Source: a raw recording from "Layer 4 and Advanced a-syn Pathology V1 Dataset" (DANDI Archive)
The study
Alpha-synuclein preformed fibrils, which seed Lewy-like aggregates, were injected into mouse primary visual cortex (V1), and neuronal calcium was imaged there in vivo months later. The collection covers layer 4 (Scnn1a-Cre:GCaMP8s mice, 3-6 months after injection) and an advanced stage (Thy1-jRGECO1a mice).

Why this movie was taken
It is one of many runs, not chosen for what it shows and possibly uneventful. It is a spontaneous activity run in a live Scnn1a-Cre:GCaMP8s mouse, 5 months after injection; the file does not say whether the mouse got fibrils or was a control. Two-photon imaging of GCaMP8s, mainly in layer 4 excitatory neurons; it brightens when they fire and does not label aggregates. Left: fluorescence, fixed contrast. Right: dF/F of the same field against each pixel's 30th percentile in this clip, black 0% to white +106%; fine speckle is noise, embossed edges are tissue motion. The clip is 59.6 s (150 frames) from a longer run at 10 Hz, 4 raw frames averaged per frame, so brief events are blurred. Frames were rigidly aligned (largest shift 1 px) and smoothed; bleaching was not corrected. Scale not recorded; the view may be rotated or mirrored.

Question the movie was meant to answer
Which cells, if any, change in fluorescence without a set visual stimulus, when, and are the changes separate or shared across the field?

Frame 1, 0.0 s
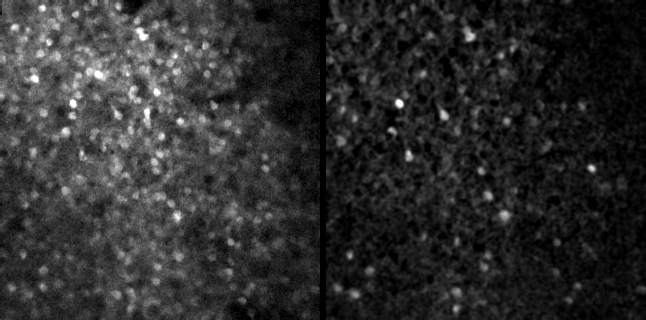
These are mainly layer 4 excitatory neurons of mouse primary visual cortex, packed as small round somata in a neuropil of dendrites and axons. Layer 4 is the main thalamic input stage: thalamic axons drive these cells, they excite one another, and local inhibitory neurons, not labelled here, limit their firing. Spikes open voltage-gated calcium channels, and GCaMP8s brightens as it binds the calcium that enters. Without a set stimulus, the run tests whether cells fire alone or together, driven by ongoing thalamic, recurrent and brain-state input. In other work, fibril-seeded alpha-synuclein pathology raised spontaneous activity and synchrony in layer 2/3 of somatosensory cortex (PMC8643497), but this animal's treatment is unknown and aggregates are unlabelled.

At the start the population is sparsely active. A few dozen scattered somata stand above their own baselines while most neurons stay near theirs and the neuropil sits only about 9% above its own, arguing against a field-wide burst. One compact soma reaches the top of the dF/F range, so it has probably just fired a burst; a neighbour is elevated along a tapering process, probably its proximal dendrite. Many cells bright in raw fluorescence show little dF/F, so their brightness probably reflects indicator level or resting calcium. One frame cannot separate rising from decaying transients, and uncorrected bleaching could slightly inflate early values.

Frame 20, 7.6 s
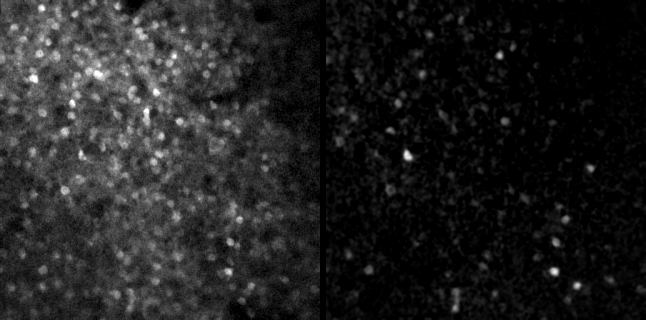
Layer 4 neurons mostly follow separate time courses, but one upswing at 5.6-6.0 s cuts across them. The soma that began at the top of the range fades over about 5 s as its calcium is cleared, then brightens again briefly. A nearby neuron strengthens by 2.4 s, sags by 5.2 s, then doubles its signal by 5.6 s and is falling by 7.6 s, which suggests repeated bursts.

Far from these, a loose group of about four neurons near the field's lower edge starts in the same interval. One leads, rising from near baseline at 5.2 s to the top of the range by 6.0-6.4 s, and its neighbours are stronger at 7.6 s as most other cells quieten. About ten neurons spread over the field rise together at 5.6 s, and a patch of neuropil in the lower middle lifts more than the rest, so brief shared thalamic or recurrent input is likely, with each cell adding its own firing.

The neuropil as a whole does not dim steadily: it flickers across the entire field from frame to frame, too fast and too uniformly for calcium alone, so movement or a whole-field brightness change is the likelier cause.

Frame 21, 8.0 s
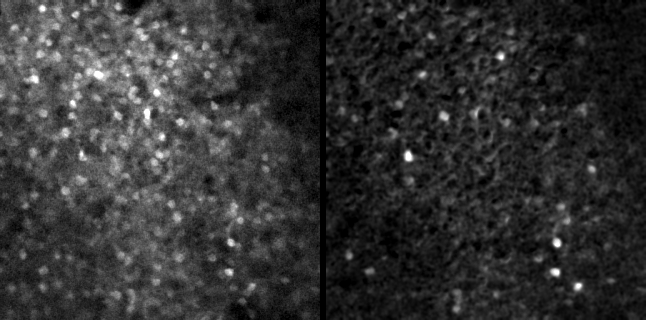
A few neurons keep firing on their own schedules while the whole field brightens by about 14% within 0.4 s. The neuropil and many weakly labelled profiles lift above baseline, but lifts as large came at 0.4, 2.8 and 5.6-6.0 s, so this is not a new state of the network. Widespread thalamic or recurrent input could load calcium into dendrites and axons, perhaps during a brain-state change. But paired bright and dark rims around cells, and a small shared displacement of the somata, show that the tissue also moved. Movement of the animal could cause both, so this is not a clear population burst.

Compact, filled somata are safer evidence. In the lower group, one neuron strengthens while two others stay high and a fourth fades, so their timing only partly overlaps. A soma in the upper middle brightens, probably a new burst. The repeatedly active neuron remains high, so the decline noted at 7.6 s has not continued.

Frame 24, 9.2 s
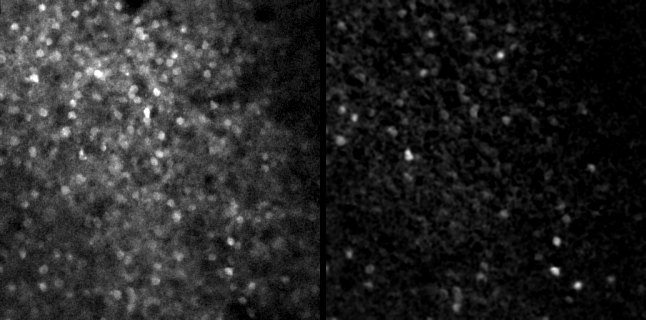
The shared rise has not grown into a population burst. Most of the extra neuropil signal and all the embossed rims seen at 8.0 s are gone by 8.4 s. A fainter diffuse lift at 8.8 s fades by 9.2 s. Tissue movement therefore probably explains much of the earlier rise, though brief shared input remains possible.

Individual neurons instead follow different time courses. A mid-field soma bright at 8.0 s is nearly back to baseline by 8.8 s, as expected if its firing stopped and pumps and buffers cleared its calcium. Three lower-group neurons and the repeatedly active cell stay elevated, dimming only slowly. GCaMP8s usually decays within a fraction of a second after a single spike, so they probably keep firing or are clearing a large calcium load. One lower neuron also shows calcium along a curved process, probably a dendrite, that fades before its soma does. Near the left edge, another soma switches on at 8.8 s, showing that activity is being replaced cell by cell.

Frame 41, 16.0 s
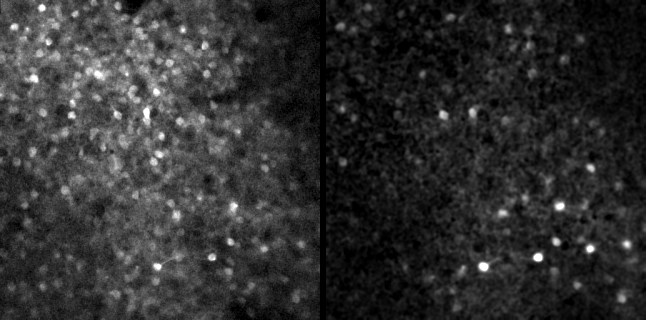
Layer 4 produces its clearest local episode so far, built up in stages on one side of the field. At 10.8 s about a dozen neurons, several in the lower right, step up together and then stay moderately active. One lower-right neuron then jumps to the top of the range at 14.8-15.2 s as a neighbour strengthens. By 16.0 s that leader is already falling, while at least five somata around it are strongly elevated. Most had been moderately active since 10.8 s; a far-right one comes from near baseline. The surrounding neuropil lifts about 10% more than the field as a whole, but the upper left stays quiet, and filled somata are hard to explain by motion. Shared thalamic input or recurrent excitation probably recruited this local ensemble; its order alone does not show that the leader drove the others.

Membership changes: two neurons from the 7.6 s group are now dim. The surge in one recruited cell loads calcium into a thin process, a dendrite or axon.

The repeatedly active neuron stays bright until about 13.6 s, then clears by 14.8 s. That duration favours continued firing over slow clearance.

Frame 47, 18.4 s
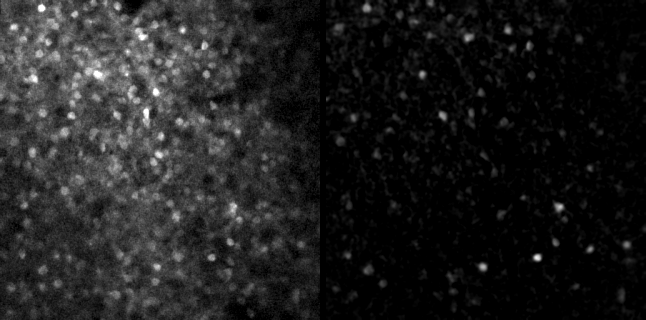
The local ensemble is winding down, with no new shared burst. Nearly all of the lower-right neurons recruited by 16.0 s dim together over 2.4 s but at different rates. The process filled at 16.0 s is almost gone by 16.8 s while its soma stays bright, consistent with faster clearance in a thin compartment with more membrane per volume. Slow somatic decline probably combines tapering firing with clearance of a large calcium load; display saturation hides the earliest part in the brightest cells. One smaller member dips by 16.8–17.2 s and recovers at 17.6 s, suggesting renewed firing.

Activity also shifts toward the opposite side: a soma near the upper edge and another at lower left strengthen at 18.0 s and remain elevated at 18.4 s, joined by several upper-field somata. The neuropil drops abruptly across the field at 18.4 s, too uniformly for local clearance alone. Reduced shared input could contribute, but a slight focus shift could also darken neuropil and alter apparent soma brightness.

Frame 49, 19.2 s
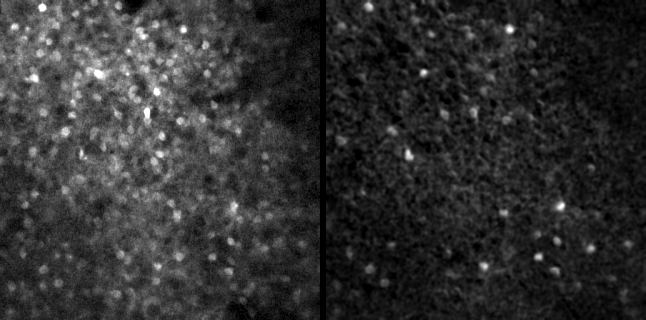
Layer 4 keeps changing cell by cell rather than entering a shared burst. The mid-left neuron that fired repeatedly until about 13.6 s, silent since, brightens at 18.8 s and is among the brightest cells by 19.2 s. Its stepwise rise probably reflects several spikes loading calcium into the soma. A neighbour above it also rises slightly, and one near the upper edge strengthens by 19.2 s, suggesting renewed firing.

The lower-right ensemble no longer behaves as one unit. Its brightest member at 18.4 s drops within 0.4 s and another stays high, while the soma that led the lower group at 6.4 s, quiet for about 2 s, returns at 19.2 s.

The neuropil stays dark at 18.8 s, then lifts across the field at 19.2 s, with dark-and-bright edging around many cells. This abrupt dip and return makes tissue or focus movement a likelier main cause than lost synaptic input, although a brain-state change accompanying movement could contribute. The lift also exaggerates small somatic increases, so only the strongest local changes are secure.

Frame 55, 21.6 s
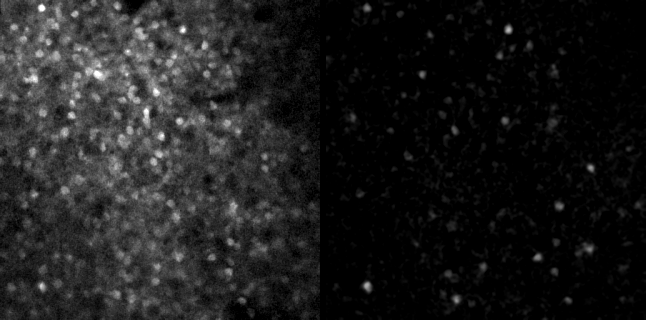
Layer 4 has a short shared upswing at 20.0-20.4 s and then starts to exchange its active neurons. Several lower-right ensemble members regain much of their 16.0 s level, and in mid-field a soma jumps to the top of the range at 20.0 s, holds through 20.4 s and is nearly at baseline by 21.6 s, which fits a short burst followed by calcium extrusion and buffering. The mid-left cell lost much of its signal within 0.4 s after 19.2 s, so movement may have exaggerated that peak.

Near the upper edge, neuropil and several profiles lift locally at 20.0 s, and one soma among them peaks at 20.8 s, possibly reflecting shared local input.

By 21.6 s the neuropil and most active cells are dim. The broad drop right after the embossed rims of 20.8 s makes movement or a whole-field brightness change a likely part of it, but the ensemble's somata also fall relative to the neuropil around them. Against this, a lower-left soma silent until 20.4 s climbs steadily from 20.8 s and another strengthens near the lower edge, so different neurons are probably starting to fire as the earlier ones stop.

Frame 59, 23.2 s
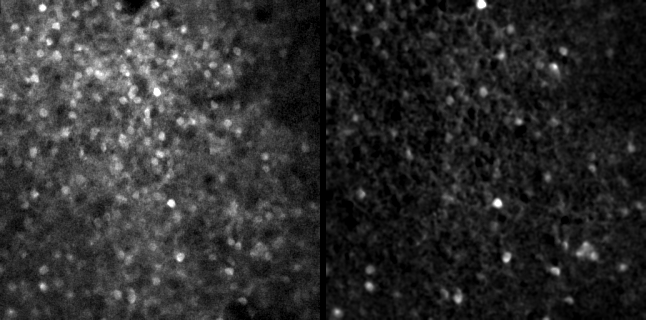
Layer 4 hands its activity from one set of neurons to another. Within about 2 s some twenty cells active for much of the run so far, including the lower-right ensemble, fall toward baseline, while about thirty that had been nearly silent rise. The two sets are intermingled over the whole field, so this is a shared switch rather than a local burst. Onsets are staggered: a soma at the upper edge reaches the top of the range by 22.4 s and stays there, an upper-right neuron strengthens from 22.4 s and by 23.2 s shows calcium along a tapering process, probably its proximal dendrite, and a weakly active mid-field neuron jumps to the top only at 23.2 s. In the lower right a compact cluster now brightens beside one fading ensemble member, but its other cells were previously quiet.

Such a switch could follow a change in brain state, gaze or thalamic input, with inhibition silencing the earlier set; nothing here reports which. In other work, many mouse V1 neurons respond to saccades even on a grey screen (PMC9534749).

Streaking at 22.8 s and dark cell outlines at 23.2 s show movement. A small focus shift may accompany the switch, but it would alter most cells at once, and about 85% change little.

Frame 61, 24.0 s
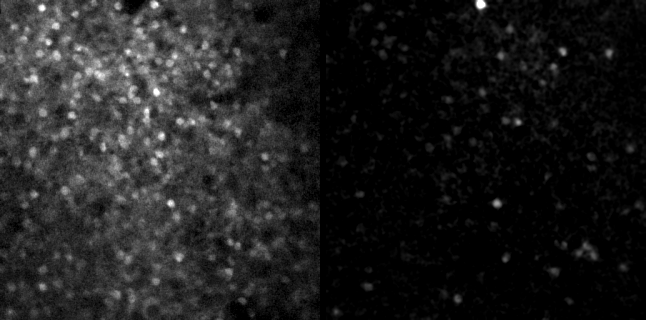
The newly active layer 4 neurons keep firing while the earlier set stays quiet, so the handover is holding. The upper-edge soma stays at the display ceiling and still gains on the neuropil around it, favouring sustained firing, and a thin process below it, possibly its dendrite, is faintly visible at 23.6 s. A far-right neuron in the upper field, weak at 23.2 s, doubles by 23.6 s and holds, so it has probably begun firing. The mid-field soma that jumped to the top of the range at 23.2 s looks dimmer by 24.0 s, but relative to its surroundings it barely declines, so its firing has probably not stopped.

A few cells do weaken: the upper-right neuron loses the signal in its process and part of that in its soma, and the lower-right cluster fades slightly.

The neuropil dims across the field in two steps, about 11% in all, as the dark cell outlines disappear. Settling tissue or another whole-field brightness change probably explains most of this, and it makes active cells look as if they were quietening together.

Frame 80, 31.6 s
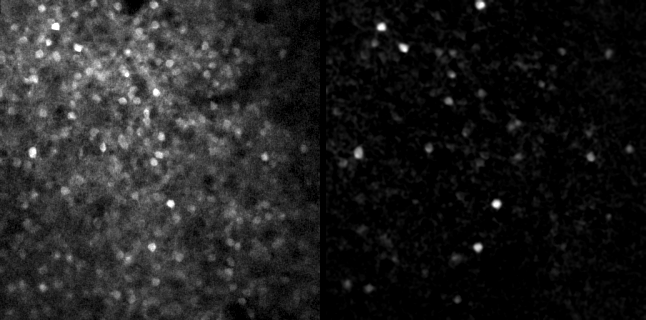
Layer 4 settles into the new set of active neurons, while the cells active before the handover stay at baseline. About four neighbours in the upper left rise together by 25.2 s, so they may share thalamic or recurrent input, but they soon diverge. One reaches the display ceiling by about 29.2 s while another sags, then surges by 30.4 s, probably a renewed burst. The other two fade, so any common drive does not fix each cell's output.

Elsewhere, a lower-field soma that was near baseline is at the ceiling by 26.4 s and declines only a little by 31.6 s, suggesting continued firing. The neuron above it weakens to less than half by 28.0 s, then recovers strongly. A left-edge neuron builds up by 29.2 s and stays active. The far-right upper neuron, near the ceiling at 24.8 s, declines slowly from then on. The upper-edge soma weakens after about 7 s near the ceiling but is still clearly active, and the lower-right cluster is gone.

The neuropil flickers from frame to frame around a low level. Such rapid reversals favour movement or whole-field brightness changes, while the selective somatic changes last for seconds.

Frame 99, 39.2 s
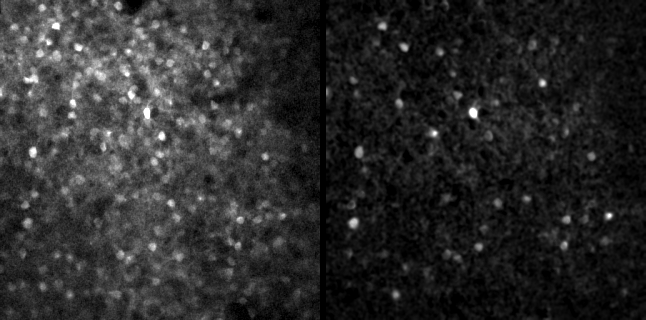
Layer 4 keeps its current set of neurons active while adding further cells. The upper-left pair rises and falls partly together: both dip around 34.0 s and recover by 36 s, so they probably share some input, although the depth of their dips differs. In the lower field, one soma fades by 34.0 s and rebounds by 35.2 s, when the neuropil is darkest, which favours renewed firing over a focus change. The neuron below it mostly clears, as does the upper-edge soma.

At 36.0 s a lower-left soma, a far-right one and an upper-left one step up together. By 38.0 s the lower-left cell and an upper-right neuron are strongly bright, and several lower-right somata and fine processes are lit. These are mostly different cells from the ensemble of 16.0 s, whose main members stay near baseline, so the same region is active with a new membership. A mid-field neuron climbs to the ceiling by 39.2 s, joined by a neighbour.

The neuropil lifts at 34.0 s with little somatic recruitment, suggesting movement or subthreshold input; the 38.0 s lift is strongest in the lower field and accompanies filled somata there, making shared drive more plausible.

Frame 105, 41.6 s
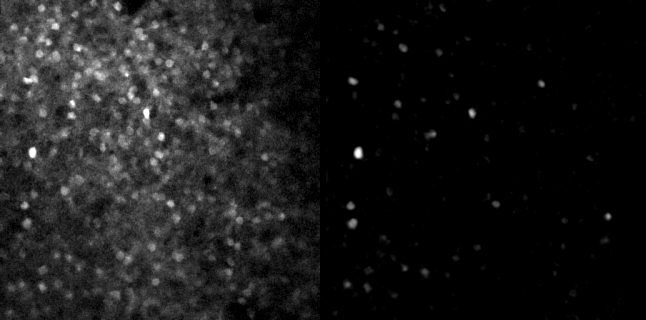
Layer 4 activity strengthens along the left side while mid-field and lower-right neurons later weaken, loosely rather than as one burst. The left-side neuron active since about 29 s surges at 39.6 s and, after small dips, is strongest at 41.6 s, favouring sustained firing. An upper-left neuron and a lower-left soma strengthen around 40.0 s. The bright neighbour just below that soma dips slightly, then rebounds by 40.8 s, suggesting renewed spikes. Shared input could bias this side, but the staggered onsets show separate outputs.

The mid-field neuron holds the ceiling through 40.8 s, then declines, probably as firing tapers and calcium is extruded. The lower-right somata lit at 38.0 s fade unevenly, with the far-right one staying bright longest.

At 41.6 s the neuropil and weak somata darken across the whole field by about 10% within 0.4 s. Withdrawal of shared synaptic drive could contribute, but such uniformity makes a focus shift or lower overall signal likely, so the simultaneous somatic dimming does not prove firing stopped.

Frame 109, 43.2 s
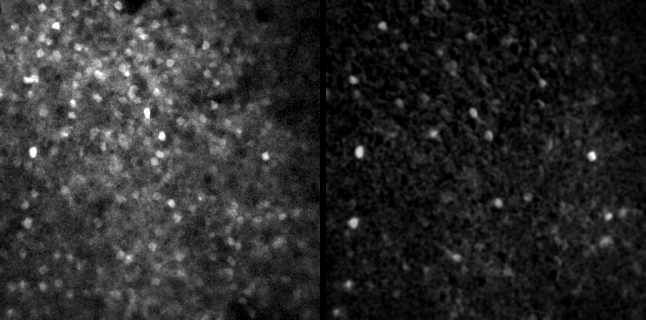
Layer 4 neurons keep starting and stopping on their own schedules. A right-side neuron near baseline at 42.0 s becomes faint at 42.4 s, strengthens through the neuropil dip at 42.8 s and nears the display ceiling at 43.2 s. Rising against the field's trend makes accumulating spikes likelier than a focus change. An upper-left soma also recovers from 42.0 s and stays active.

The left-side neuron remains near the ceiling, favouring continued firing. In the lower-left pair, the upper soma clears by 43.2 s while the lower strengthens, so any shared input does not fix both outputs. The far-right soma of the group lit at 38.0 s persists with only weak, changing company.

The neuropil lifts by 42.4 s, drops at 42.8 s and returns at 43.2 s with streaked edges in the upper field. These rapid reversals strengthen the case for tissue or focus movement behind the 41.6 s darkening, though shared synaptic input could add to the lifts.

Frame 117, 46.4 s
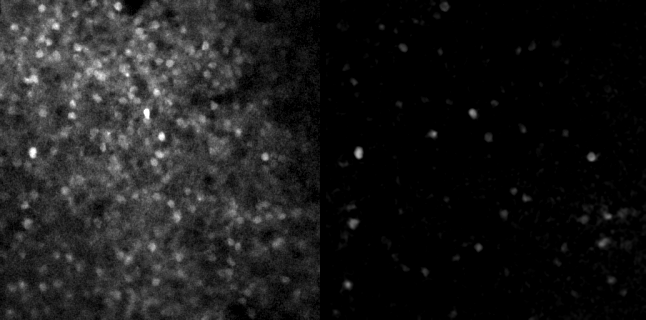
Layer 4 settles into lower, sparse activity, with brief bursts at separate sites and no shared event. The right-side neuron peaks at 43.6 s, loses about a quarter of its signal within 0.4 s and then holds that level, so its firing probably slowed rather than stopped. A lower-field soma at a low level at 43.2 s jumps up by 43.6 s, falls within 0.8 s and partly rebounds at 45.2 s, when the neuropil is dark, suggesting a second, smaller burst. A mid-field neuron likewise strengthens at 44.4 s as the field dims, then declines.

The lower-left soma drops to a third at 44.8-45.2 s and recovers by 46.0 s. The left-side neuron looks dimmer over the same frames, but much of that follows the field's darkening; it dips most at 45.6 s and is strong again at 46.4 s, so the two do not fall together. Lower-right neurons remain only weakly engaged.

The neuropil keeps dipping and lifting, and is very dark by 46.4 s. Small focus shifts or whole-field brightness changes remain a likely cause, with reduced synaptic drive possible.

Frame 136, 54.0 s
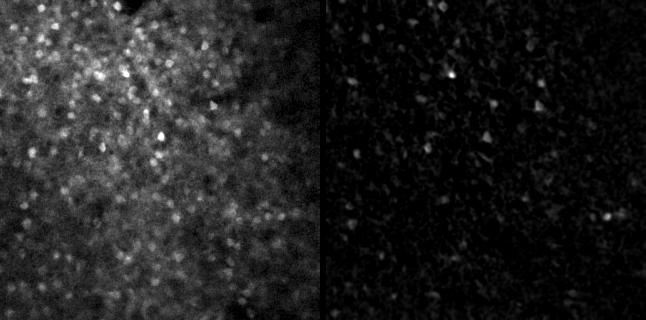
Layer 4 neurons that had fired for many seconds now wind down, and different cells take over without a shared burst. The left-side neuron regains the display ceiling at 47.2-47.6 s, confirming renewed firing, steps down by 50.4 s, holds at a lower level to about 53 s and is faint by 54.0 s. Its slow, staged loss fits tapering firing better than simple clearance. The right-side neuron fades by 50.4 s, whereas a mid-field neuron stays bright until then and mostly clears by 51.6 s. A lower-left soma peaks briefly at 49.2 s.

The neuropil lifts at 47.6, 48.8 and 50.4 s, with textured edges, and is dark in between, with few recruited somata, so movement is likelier than a population burst, though subthreshold input could add to it. By 52.8 s only a few cells, the left-side neuron among them, stand out.

At 54.0 s an upper-field soma nears the ceiling, two upper-right somata strengthen and a far-right one rebounds. These are probably new spikes, but angular cell outlines suggest motion, making the weaker increases uncertain.

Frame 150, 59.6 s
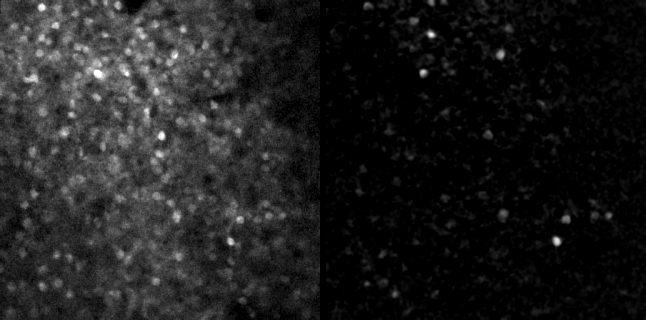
Layer 4 ends the clip by bringing back part of the set that was active before the handover at about 22 s. The upper-field and upper-right somata that brightened at 54.0 s mostly fade by 54.8 s, fitting brief bursts, perhaps exaggerated by motion. An upper-left neuron from the early set then brightens by 56.0 s and stands out at 56.8 s, when the rest of the field is darkest, so renewed firing is likelier than a focus change. It stays active to the end, and a small lower-left group is briefly active around 56.8-57.6 s.

From 58.4 s several lower-right somata rise against dim neuropil. The neuron that led the 14.8 s episode is among them and holds near the ceiling at 59.6 s as a neighbour to its left weakens, but the strongest members of 16.0 s stay silent. Two early-set neurons in the upper field also surge at 59.6 s. The return is partial: under half of the early set is elevated.

The neuropil's diffuse lift at 56.0 s collapses by 56.8 s and partly returns, again suggesting focus or brightness shifts. Across the clip, firing is staggered in detail, with local co-activity and one shared change of membership near 22 s, but no secure field-wide burst; none of this identifies the animal's treatment.

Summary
Layer 4 excitatory neurons receive thalamic input, excite one another and are restrained by inhibitory cells not labelled here. Their spikes admit calcium, which GCaMP8s reports, and buffers and pumps then clear it. Without a set stimulus, the network stayed sparsely active, but its membership changed once across the whole field. Up to about 21 s one scattered set of neurons was active, with brief shared upswings at 5.6, 10.8 and 20.0 s and the clearest local episode at 14.8-16.0 s, when at least six lower-right neurons became strongly elevated while the upper left stayed mostly quiet. Between about 20.8 and 24 s some twenty of these early cells fell toward baseline as about thirty nearly silent ones, intermingled with them, rose. The new set then dominated and drifted slowly in membership: an upper-edge cell stayed bright from 22.4 s for about 10 s, an upper-left group rose near 25 s, and a left-side cell was active from about 29 s, surged at 39.6 s and was faint by 54 s. Activity was low by 52.8 s, and part of the early set returned from 58.4 s. The field's brightness also flickered from frame to frame, probably largely through movement or other whole-field signal changes, and declined by about 10% over the clip.

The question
The movie answers it largely. Individual neurons clearly change without a set stimulus, and in detail mostly on separate schedules: the upper-edge and mid-field cells at 23.2 s and the left-side cell at 41.6 s are good examples. Two kinds of sharing stand out. One is local co-activity, clearest at 16.0 s and weaker at 38.0 s. The other is field-wide but not a burst: a coordinated exchange of active cells near 22 s, with about 55 of 378 measured somata switching, against 10-23 between other periods. No field-wide burst is secure. Diffuse changes at 8.0, 18.4-19.2 and 41.6 s coincide with signs of movement or are too uniform to assign to neurons. Frame averaging, display saturation and the dF/F baseline limit onset order and amplitude. The clip cannot establish who drives whom, the brain state or an effect of fibrils.

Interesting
1. The active set switched near 22 s, and part of the early set returned at the end. Similar switches appear in another spontaneous run from this mouse and in one from another mouse, so they are not peculiar to this clip. A change in brain state, gaze or thalamic input could select one set while inhibition silences the other; in other work many mouse V1 neurons respond to saccades on a grey screen (PMC9534749), although V1 layer 4 was less responsive to saccades than deeper layers (PMC10506534). Confidence in the switch is high; in its cause, low. A small focus shift may accompany it, but most cells changed little. Test: record pupil, eye position and running, and image several planes at once.

2. The lower-right region was active repeatedly (16.0, 23.2, 38.0 and 58.8 s), but mostly with different cells: the strongest members of 16.0 s were near baseline at 38.0 and 59 s, and only a few, including the leader of 14.8 s, came back at the end. This argues against one stable ensemble and for a region whose neurons are recruited in varying subsets. Confidence is moderate. Test: extract motion-corrected traces from the full run, compare with time-shifted surrogates, and map tuning or connectivity.

3. A few neurons stayed bright for many seconds, such as the left-side cell. This suggests sustained or repeated firing, possibly raised excitability, though high indicator expression or slow calcium clearance could contribute. Confidence in the persistence is high, in its cause low. Test: cell-attached recording with imaging, compared between fibril and control mice.

